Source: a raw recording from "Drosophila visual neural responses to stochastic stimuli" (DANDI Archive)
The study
The authors alter ion channel expression in single cell types of the fly's motion-detection circuit and ask how the timing of excitatory and inhibitory inputs affects the speed tuning of motion detection. Tm3 cells are excitatory medulla inputs to T4, the direction-selective cells for light edges.

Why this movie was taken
It is one of many recordings made to measure visual responses of individual cell types with and without manipulation; it was not chosen for what it shows. A living female Drosophila with RNAi against the potassium channel slowpoke in Tm3 (Tm3_ArcLD_SloRNAi) is imaged in the optic lobe by two-photon microscopy (930 nm). The single grey panel is fluorescence of the voltage indicator ArcLight in Tm3, which dims slightly on depolarisation. The session used visual stimuli, but what was shown during this clip is not stored. 195 frames cover 0 to 59.69 s, each an average of 4 raw frames, with times based on a stated 13 Hz (the series header says 3 Hz, taken as an error). Averaging and 1 px smoothing may hide fast or small voltage signals. Stored frames appear already motion-corrected, so black margins or jumps may occur; bleaching is uncorrected. Horizontal stripes or uniform flicker are probably stray stimulus light. Contrast is fixed; orientation may be rotated or mirrored; scale is not recorded.

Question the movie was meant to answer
Does ArcLight fluorescence in slowpoke-RNAi Tm3 neurons change over time during a visual-stimulus session, and if so where and how fast?

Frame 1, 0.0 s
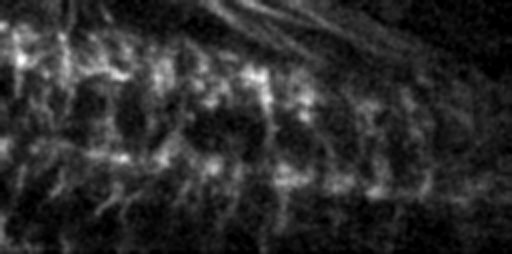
Tm3 neurons are columnar cells of the fly medulla. Each is known to send a neurite from a soma in the outer cortex into the neuropil, branch in the distal layers, arborise again near M9/M10, and continue to the lobula. Light increments reach them largely through L1, whose glutamate is inhibitory: when light hyperpolarises L1, Tm3 is released and depolarises, mostly with graded signals, and excites T4 dendrites in M10. Slowpoke encodes the BK channel, a potassium channel opened by calcium and depolarisation, so its knockdown probably alters repolarisation and hence the timing of Tm3's signal to T4. The session asks how these membranes follow visual input, with ArcLight dimming slightly as they depolarise.

Here the repeating Tm3 columns are intact: knotted arbors fill one broad layer, thin neurites cross a sparsely labelled gap, and compact terminals form a second layer. I read these as the distal arbors and the M9/M10 terminals, with the finer processes beyond as axons heading for the lobula and the oblique bundle outside as neurites probably entering from the cortex. The brightest knots mark dense ArcLight-bearing membrane, not hyperpolarised cells, because one frame cannot separate expression and focus from voltage. This frame is therefore a structural baseline, with resting potential and stimulus state unknown.

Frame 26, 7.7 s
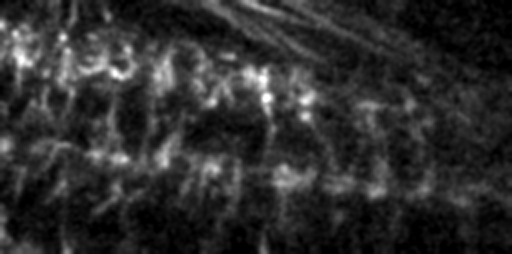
The Tm3 membranes brighten together by a few percent in the second half of this interval, a change too small to catch by eye. From about 4 s to 7.7 s the distal arbors gain roughly 5% and the M9/M10 terminals rather more, while the dark surroundings hardly change. ArcLight brightens on repolarisation, so the Tm3 population may be relaxing from a more depolarised state. As the rise begins, the stray light behind the cells turns from irregular fluctuation to fine regular banding, which suggests that the visual stimulus changed. ArcLight's main response takes tens of milliseconds in cultured cells (PMC7540930), so a rise over seconds is not set by the indicator; slow adaptation or a change in cell pH could be.

Movement is the larger visible change. Within the first 1.2 s one distal arbor sharpens into a curved branch, as the living brain probably settles in depth. At 4.9 s the arrangement changes within one averaged frame: the neurite beneath that arbor becomes continuous, axon stretches appear beyond the terminals, and most of the earlier layout is back by 5.8 s. Growth is far too fast an explanation, so the optic lobe probably moved briefly in depth.

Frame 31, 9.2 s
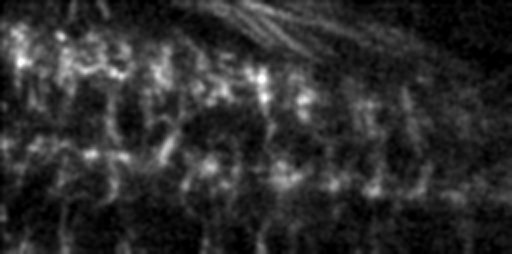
The living optic lobe probably moved in depth between 8.9 and 9.2 s, bringing a neighbouring slice of the Tm3 array into focus. Until then the cells kept their layout, with only faint neurites flickering. Then, within one averaged frame, the paired neurites below a distal arbor fade while a neurite beside them resolves down to its M9/M10 terminal. Separate stretches of axon also appear beyond that layer, and the oblique bundle changes its strands. The same set of processes came into view at 4.9 s, so the tissue has probably visited this slice before.

Depolarisation would dim ArcLight along existing membrane; it would not swap one process for another, with gains and losses side by side in the same layer. Growth is far too slow. A muscle contraction or gut movement in the head could push the brain this way, though neither is visible. Lateral motion correction cannot undo a depth shift, so an arbor leaving focus here would mimic depolarisation. Just before the shift the Tm3 membranes were near the top of their slow rise, but brightness in this slice cannot be compared with that.

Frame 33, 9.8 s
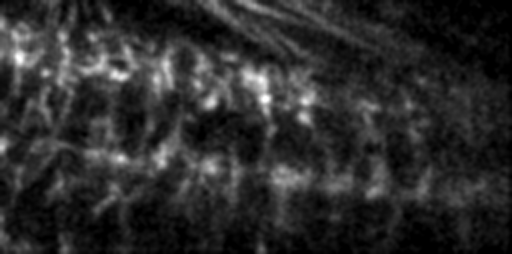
The living optic lobe is probably returning to its earlier depth, so the 9.2 s shift was a brief displacement and recoil. The neurite that had just resolved down to its M9/M10 terminal weakens at 9.5 s and is broken up by 9.8 s. Most axon stretches beyond that layer fade by 9.5 s, as the short oblique processes seen before the shift come back just below the terminals. By 9.8 s slanting neurites cross the gap again and the array closely matches its layout before 9.2 s.

The distal knots and many terminals hold their places throughout. Tm3 collaterals in the distal strata are known to spread beyond their own column (PMC5435463), so they probably extend far enough in depth to stay in view, whereas thin neurites leave focus with a small shift. Depolarisation could dim a neurite but would not bring others back at different angles. Any voltage response is best sought in the persistent knots, and only once the tissue has settled.

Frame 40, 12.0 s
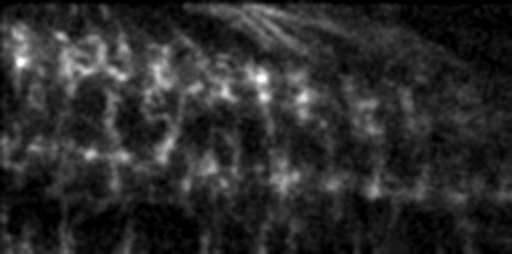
The optic lobe probably lurched to another depth between 11.7 and 12.0 s, after holding nearly still for about two seconds. From 9.8 to 11.7 s the Tm3 arbors, slanting neurites and terminals keep their contours. In that steady window the distal arbors dim by a few percent from their level near 9 s, which could reflect Tm3 cells beginning to depolarise; the terminals show no clear matching fall yet. The stray light is irregular again through this window, so the stimulus has probably changed.

At 12.0 s, a neurite runs from the distal layer to its M9/M10 terminal beside a newly resolved curled branch, while oblique processes below the terminals vanish and upright axon stretches appear beyond. This is closely the 9.2 s slice, so the brain probably moves along a repeatable path. An empty strip along the top edge suggests sideways movement too, which the registration corrected. Such abrupt shifts fit intermittent muscle or gut movement, though neither is visible. Some distal knots also change shape, so brightness cannot be compared across the jump.

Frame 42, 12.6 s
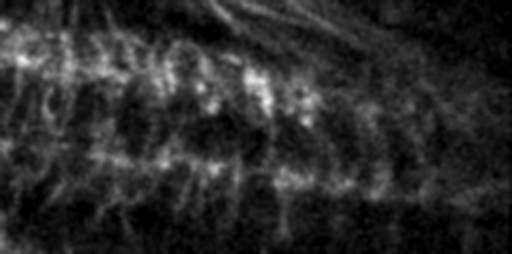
The optic lobe probably recoils here, and swings slightly past its resting depth before settling. The Tm3 array keeps the displaced layout at 12.3 s, then changes within one averaged frame: the neurite ending in a bright terminal and the curled branch beside it fade, while slanting neurites cross the gap and oblique processes return below the M9/M10 terminals. The upright axon stretches largely vanish. The empty edge strip goes too, and the array now lies slightly offset the opposite way, which is why an overshoot is likely.

The image is also the haziest so far, so this average probably includes tissue still in motion. The 9.2 s shift was similarly short, and both fit a quick displacement and recoil, perhaps from muscle or gut contraction; neither cause is visible.

One bright Tm3 column stays in view, but its two stacked distal knots become one elongated patch. Motion blur or different membrane could each do this, so its brightness cannot be read as voltage across the jump.

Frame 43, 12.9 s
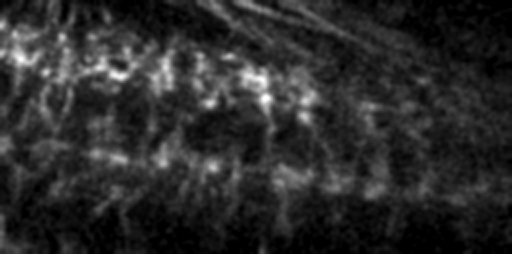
The optic lobe probably comes to rest here, or nearly so, after the recoil. Within one averaged frame the hazy distal Tm3 arbors resolve into beads and fine branches: one becomes a ring with a bright lower rim, and two neurites beneath its neighbour close into a loop. The bright column's elongated patch separates again into stacked knots, which supports motion blur at 12.6 s rather than a lasting change in that column.

Hyperpolarisation would brighten ArcLight along existing membrane, but here the knots gain as the spaces between them darken, which fits sharper focus or less motion within the average. Depth has probably changed a little too, since several oblique processes below the M9/M10 terminals fade while a neurite crossing the gap appears. The terminals stay in place, and any voltage change across these two moments cannot be separated from the movement.

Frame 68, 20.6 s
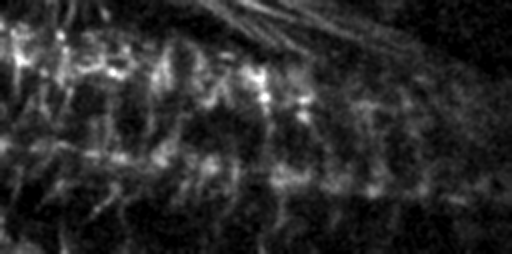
The Tm3 array brightens and then begins to dim as a population while the optic lobe stays at one depth. From about 13.5 to 18.5 s the distal arbors gain about 7% and the M9/M10 terminals about 10%; by 20.6 s both have lost part of it. This repeats the rise seen before 9 s, about 10 s later, and again the stray light is finely banded during the rise and irregular once the fall begins. Dark surroundings hardly follow, so added light does not explain it. The simplest reading is a slow stimulus-linked ArcLight signal, repolarisation followed by renewed depolarisation, though a pH change or an instrument effect tied to the stimulus would look alike.

Focus explains the rhythm poorly, because the ringed distal arbor, the bright column's stacked knots and the terminals keep their contours, with only a slight waver at 16.9 s. Fine processes do change: the neurite beneath the ringed arbor becomes traceable across most of the gap by 19.4 to 20.6 s, while the loop beside it loses its closed lower end. Those unequal changes fit small focus shifts. Slowpoke loss would probably alter faster response timing, which these averages cannot test.

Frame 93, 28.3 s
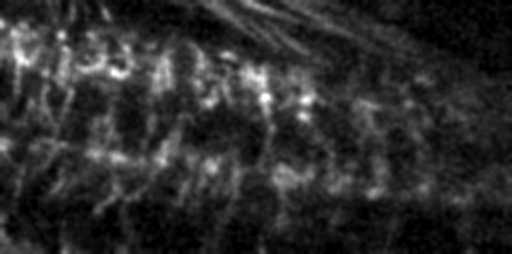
The Tm3 membranes complete a slow dimming and brighten again, with the optic lobe near one depth. The distal arbors and M9/M10 terminals reach their lowest level around 23.5 s, then climb about 9% by 28.3 s. The low falls about 10 s after the previous one, so the population signal is now repeating in step with changes in the stray light: falling while that light is irregular, rising while it is banded. Shared dimming with contours unchanged is what depolarisation of the whole Tm3 population would produce, though the slow course leaves adaptation, pH and instrument gain as possibilities.

Small focus changes probably ride on top. The neurite beneath the ringed arbor, traceable until about 27 s, is faint again at 28.3 s, while the two neurites beside it converge at their lower ends. The bright column's neurite becomes continuous through a small swelling, probably a varicosity, towards the M9/M10 layer. At 24.6 s the arbors soften together and recover by 25.8 s; knots and fine branches blur rather than simply dim, so brief movement is likelier there.

The return to the earlier bright level argues against strong bleaching. Fast responses remain untested.

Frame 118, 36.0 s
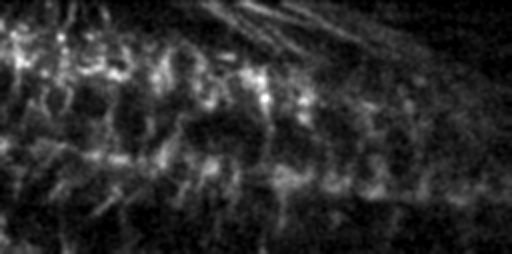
The Tm3 array runs through another slow cycle: the distal arbors and M9/M10 terminals dim together by about 9% from 28.3 s to a low near 33 s, then are recovering by 36.0 s. The low again comes about 10 s after the last, as the stray light switches from irregular to banded. That regularity and the shared fall in both layers fit a stimulus-linked depolarisation, with pH or instrument gain not excluded.

The optic lobe meanwhile wavers through small focus changes. The two paired neurites nearly meet at 28.3 s, lose that junction by 29.5 s, converge again around 32 s and end as an open, bowed pair at 36.0 s. The bright column's neurite weakens, is clearly continuous at 34.8 s, then fades again. At 34.5 s the whole array softens for one averaged frame and shows a trace of the slice seen at 9.2 and 12.0 s, probably a small displacement of the same kind. Irregular wobble, perhaps from muscle or gut movement that is not visible, fits these better than steady drift.

The slow dimming is best measured in the many knots and terminals together. Slowpoke-dependent timing remains untested, and signals in single thin neurites would be easily confused with motion.

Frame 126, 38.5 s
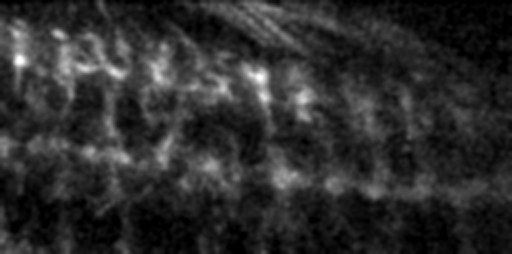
The optic lobe probably lurches to another depth between 38.2 and 38.5 s. Through the preceding 2.2 s the Tm3 array keeps its layout, apart from one blurred moment at 37.8 s that probably reflects brief motion, and its arbors brighten by a few percent towards the top of their slow cycle.

Then, within one averaged frame, the ringed arbor opens as a branched, V-shaped arbor appears with it, while the neurite beneath, previously faint near its top, becomes continuous almost to its M9/M10 terminal. A curled branch appears beside it. The paired neurites lose their loop, and most oblique processes below the terminals fade. This combination matches the 12.0 s slice, so the tissue has probably revisited a similar depth. The unequal gaps between lurches argue against a regular rhythm and fit sporadic muscle or gut movement, though neither is visible.

Several distal knots and terminals soften or dim, but new membrane appears alongside them, so shared depolarisation is a poor explanation for this step. Voltage can be compared only between such jumps.

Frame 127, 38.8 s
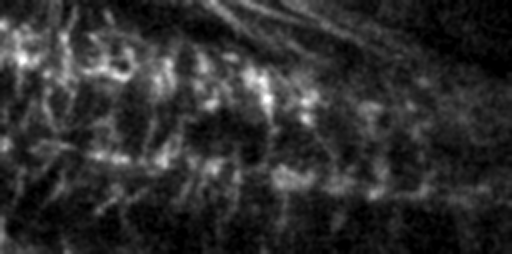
The optic lobe probably recoils towards its earlier depth here, so what I called a lurch to another depth at 38.5 s is better read as a brief excursion, seen in a single averaged frame. The branched V-shaped arbor closes into a ring with a bright lower rim, and the paired neurites beside it return as an open, bowed pair. Oblique processes reappear below the M9/M10 terminals, while the neurite beneath the ring loses its upper stretch. The return may not be exact, since a slanting neurite now crosses the gap next to it.

The same Tm3 membrane coming back argues against remodelling, and this mix of gains and losses does not fit shared repolarisation. The timing matters, though: a knot leaving and re-entering focus within about 0.6 s could look like a brief ArcLight dip and recovery, which is what a light-evoked depolarisation would resemble. Any slowpoke effect on repolarisation would need such excursions excluded first.

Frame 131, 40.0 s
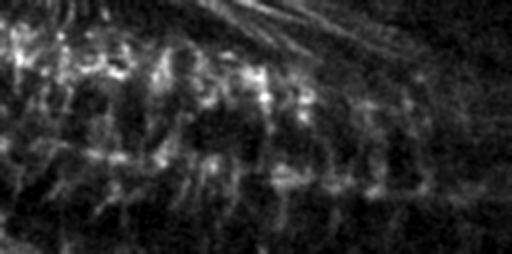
The optic lobe stays close to the depth it recoiled to, so the 38.5 s excursion left no lasting displacement of the Tm3 array. The ringed arbor keeps its bright lower rim, and the stacked knots and M9/M10 terminals hold their places through 40.0 s.

Small focus changes probably continue. The slanting neurite beside the ring is patchy at 39.4 s, continuous towards the terminal layer at 39.7 s and faint at 40.0 s. The lower parts of the paired neurites and the bright column's neurite weaken at 40.0 s too. Thin processes in several columns therefore fade together, which alone could suggest depolarisation, but ArcLight usually dims only by a few percent, too little to erase a process, and the knots above them stay bright. A slight depth shift explains this more simply, though a small voltage signal could be hidden within it. Slowpoke's effect on response timing remains untested.

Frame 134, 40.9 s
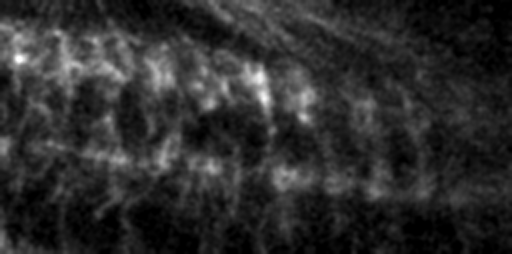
The optic lobe probably lurches again between 40.6 and 40.9 s, about 2.4 s after the 38.5 s excursion. Through 40.6 s the Tm3 arbors hold still, and neurites beneath the ringed arbor and its neighbour become traceable across the gap, so the fading at 40.0 s was a brief wobble. Then, within one averaged frame, the ring collapses into a slanting band, the bright column's stacked knots fuse into an elongated patch, and the M9/M10 terminals and oblique bundle blur.

The fused patch recalls 12.6 s, so this frame may also average over moving tissue. The ring's bright rim dims, but neighbouring membrane brightens and a knot several columns away stays bright, which argues against shared depolarisation.

The lurches at 9.2 and 12.0 s were also close together, so movement may come in bouts, perhaps from muscle or gut activity. Tm3 voltage cannot be read across this change.

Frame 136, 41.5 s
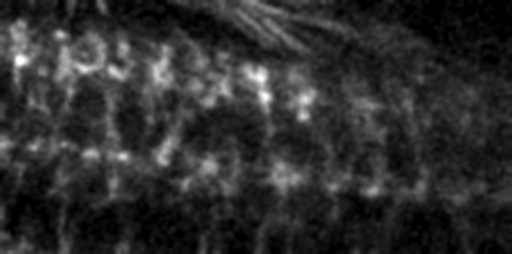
The optic lobe probably comes almost back to rest at 41.2 s and is then displaced again by 41.5 s. At 41.2 s the ringed arbor shows its bright lower rim around a dark centre and the stacked knots part, while the M9/M10 terminals stay hazy. This supports the idea that the 40.9 s frame blurred moving tissue.

By 41.5 s the array has changed once more within one averaged frame. The ringed arbor opens towards a hook, while a neighbouring distal arbor closes into a full ring. The neurite beneath becomes continuous to its terminal and on beyond it, the oblique processes below the terminals are largely gone, upright axon stretches sharpen, and the oblique bundle splits into separate strands. These are the processes seen at 9.2, 12.0 and 38.5 s, so the Tm3 array has probably been pushed to that same slice, not settled.

The rim's dimming and recovery between 40.6 and 41.2 s would mimic an ArcLight response, but it goes with reshaped contours and points to movement, leaving slowpoke's effect untested.

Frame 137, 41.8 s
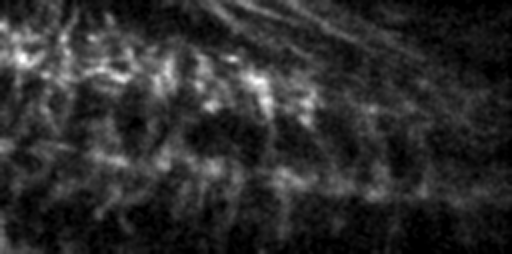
The optic lobe probably recoils from the 41.5 s displacement and overshoots its resting depth, as it did at 12.6 s. Within one averaged frame the neighbouring arbor that had formed a full ring gives way to a bowed line of membrane that seems to join the ringed arbor's curved base, and the neurite below is lost across most of the gap. Beyond the M9/M10 terminals, upright axon stretches disappear as branching oblique processes emerge, and the bundle outside the neuropil is cut along longer, more widely spread strands. The array lies slightly offset in the opposite direction from 41.5 s. The apparent bridge between arbors probably reflects overlap at a different depth, not a new contact.

The frame is also somewhat hazy, so it probably averages over tissue still moving. The bright column keeps its distal knots and neurite while the compact terminals near the ring turn hazy, an unevenness that shared depolarisation would not produce. Three displacements within about 3 s, at 38.5, 40.9 and 41.5 s, strengthen the case for bouts of movement, perhaps muscular or gut-driven, and leave Tm3 voltage unreadable here.

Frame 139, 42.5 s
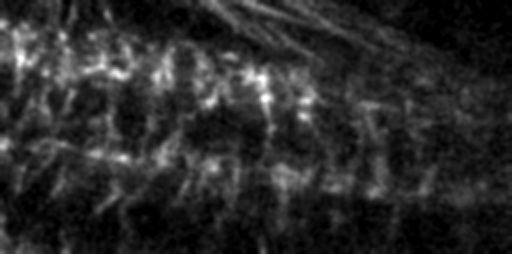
The optic lobe probably returns from the overshoot and comes close to rest within one averaged frame. By 42.2 s the ringed arbor has regained its bright lower rim, the bright column's fused patch has parted into stacked knots above a small swelling, and slanting neurites and oblique processes around the M9/M10 terminals have sharpened. Beside these contours the 41.8 s view looks hazy, which fits tissue caught in motion there.

The Tm3 array then largely holds its layout. At 42.5 s the neurite beneath the ring is easier to follow to its terminal, while the neurite next to it fades, and strands of the outer bundle separate, which fits residual settling. Knots brightening as the gaps between them darken points to refocusing rather than repolarisation. The persistence of oblique processes, unlike at 41.5 s, indicates a return to the resting slice. Slowpoke's effect on timing remains untested.

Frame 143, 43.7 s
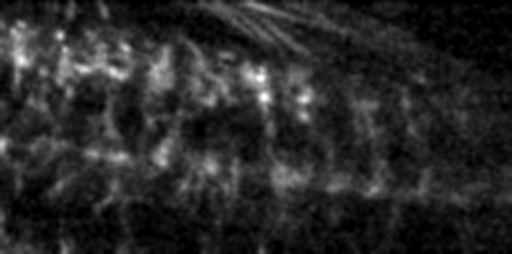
The optic lobe holds the Tm3 array near one depth until 43.4 s, then probably shifts slightly by 43.7 s, so the rest I described at 42.5 s was brief. Through the hold, the ringed arbor, stacked knots and M9/M10 terminals keep their places. The paired neurites nearly close into a loop at 43.1 s and open again by 43.4 s, the same reversible focus wobble seen earlier.

At 43.7 s the paired neurites break into short stubs, while the neurite beneath the ring becomes traceable from near the arbor almost to its terminal. Farther along the distal layer, an arched arbor gives way to a slanting branch, and the outer bundle resolves into closely spaced strands. The ring's rim weakens, but the stacked knots stay bright, and these opposite changes fit a new optical slice better than shared depolarisation. The ring itself survives, making this milder than the earlier lurches, though voltage still cannot be compared safely across it.

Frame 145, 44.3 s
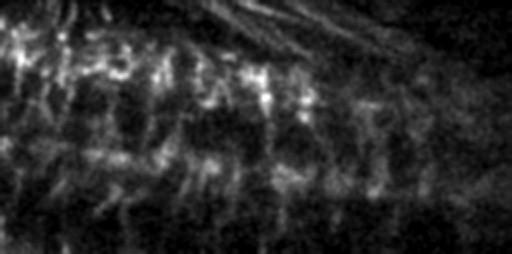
The optic lobe eases back from the 43.7 s displacement, so that slice was another brief excursion rather than a new resting depth. Most of the return happens within one averaged frame, much as after 38.5 s. By 44.0 s the Tm3 array already matches its resting layout, and one of the paired neurites lengthens from its stub across the gap to the terminal layer; by 44.3 s the two converge again at their lower ends. The ringed arbor closes around a dark centre as the neurite beneath it fades, while another resolves below the adjacent arbor. The slanting branch farther along gives way to an upright, beaded arbor with a bright base.

Short axon stretches beyond the M9/M10 terminals also sharpen, so slight settling probably continues. The distal knots gain contrast while some terminals soften, which fits a slight change of depth or tilt better than Tm3 cells repolarising together. Slowpoke's effect on response timing remains untested.

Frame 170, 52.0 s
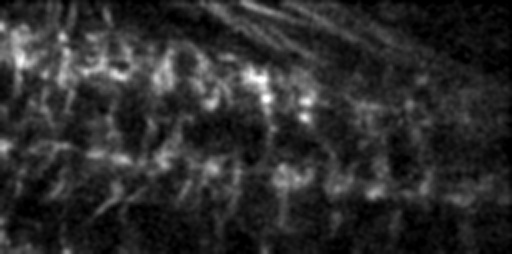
The bout of brain movement has ended, and the slow Tm3 signal shows plainly again. With the optic lobe at one depth for almost 8 s, the distal arbors brighten by about 4 to 5% to a high around 48 to 49 s and are dimming by 52.0 s, with the M9/M10 terminals following the same course. The high lies about 10 s after the one before the lurches, so the cycle carried on through the bout. Because it repeats in step with the switch from banded to irregular stray light, it is probably stimulus-linked and may report renewed depolarisation of the Tm3 population.

No displacement interrupts this stretch, but small focus changes persist. The neurite beneath the ring, faint at 44.3 s, is traceable to near the terminals by 45.5 s and patchy again at 52.0 s, while a bead, perhaps a varicosity, stands out at 49.5 s on the neurite next to it and then softens. Oblique processes below the terminals are sharper at 52.0 s than at 44.3 s. The ring's rim softens at 50.8 s and partly recovers, too ambiguous to call a response on its own.

This is the best stretch for measuring slow signals. Slowpoke's effect on faster ones remains untested.

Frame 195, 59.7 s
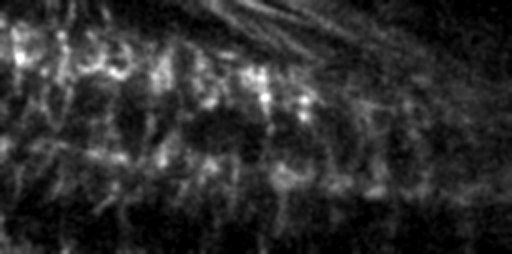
The Tm3 array completes one more slow cycle before the clip ends. The distal arbors and M9/M10 terminals reach a low at about 53 s and then climb together by roughly 10% to a high near 59 s, about 10 s after the previous high. The highs at the start and end of the minute agree within about 2%, so there is almost no net bleaching and no lasting shift in resting level.

The optic lobe stays near one depth throughout, extending the quiet stretch since 44.3 s to about 15 s, which supports the reading that the larger lurches came in bouts. Small focus wobble continues: at 53.2 s the oblique processes below the terminals blur, and they sharpen again by 56.0 s, while the paired neurites converge into a loop by 58.5 s. By 59.7 s several terminals and oblique processes soften as the distal knots stay bright, which favours a slight depth or tilt change.

The lasting distal layout argues against remodelling. Sharp rearrangements in this clip are best explained by movement, but the shared few-percent rhythm is not. Whether it is voltage, and whether slowpoke knockdown shapes it, needs stimulus timing and a matched control.

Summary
Tm3 neurons relay light increments from L1 to T4. Their distal medulla arbors, thin crossing neurites and terminals near M9/M10 form a repeating array, from which axons probably continue toward the lobula. ArcLight dims slightly when these membranes depolarise.

Two kinds of change run through the minute. The first is a slow population rhythm: arbors and terminals brighten together for about 5 s and dim for about 5 s, with highs near 8.5, 18.5, 28.5, 38.5, 48.5 and 58.5 s. The second is brain movement through the focal plane. A neighbouring slice of the same cells appears at 4.9, 9.2, 12.0, 38.5 and 41.5 s, more weakly at 34.5 and 43.7 s, and recoils at 12.6 and 41.8 s probably overshoot rest; at 40.9 s moving tissue blurs. Neurites vanish as neighbours appear and the old contours return, which fits neither growth nor voltage. The array is otherwise unchanged, and the first and last highs agree within about 2%, so bleaching is negligible.

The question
Yes. Fluorescence falls by about 6 to 8% from high to low in the distal arbors and by about 4 to 10% in the M9/M10 terminals, in five successive cycles of about 10 s. Frames at 28.3 and 33.2 s, or 48.6 and 53.2 s, lie near a high and a low. Frames without lurches carry the rhythm equally, image sharpness does not follow it, and dark regions barely change, so neither focus nor added stray light explains it. It keeps step with the stray light, rising while that is finely banded and falling while it fluctuates irregularly. It is therefore probably stimulus-linked, and the falls may be sustained Tm3 depolarisation, but pH, adaptation or instrument gain could contribute. Local changes within about 0.3 s are mostly movement. Two other slowpoke-RNAi flies and a cacophony-RNAi fly show a 10 s rhythm of about 3 to 5%, so it is not special to slowpoke loss. The two control clips lack a clear 10 s cycle but may have been filmed under another stimulus, so they do not show what slowpoke loss changes. Responses lasting fractions of a second remain untested.

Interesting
1. The fluorescence ramps over seconds, although ArcLight's main response takes about 47 ms in cultured cells (PMC7540930). Slow adaptation of Tm3 or its inputs is possible; so is acidification, since ArcLight's fluorophore is pH-sensitive (PMC4603945), though that source considers pH a lesser concern in neurons. I am confident of the rhythm, not of its cause. Stimulus timing and a voltage-insensitive pHluorin would separate these.

2. Larger displacements cluster at about 5 to 13 s and 38 to 44 s and revisit one slice, as if the brain were pushed along a fixed path and sprang back. They fall at scattered points of the 10 s cycle. Muscle, gut or feeding movements could cause them; movement is nearly certain, its cause is not. Filming the proboscis and body during imaging would test this.

3. The bright column's crossing neurite carries a small swelling, seen at 28.3, 42.2 and 59.7 s. It could be a varicosity holding synapses or mitochondria, or a branch seen end-on. Confidence is low to moderate; a depth stack with synaptic and mitochondrial markers, compared with Tm3 electron-microscopy reconstructions, would decide.

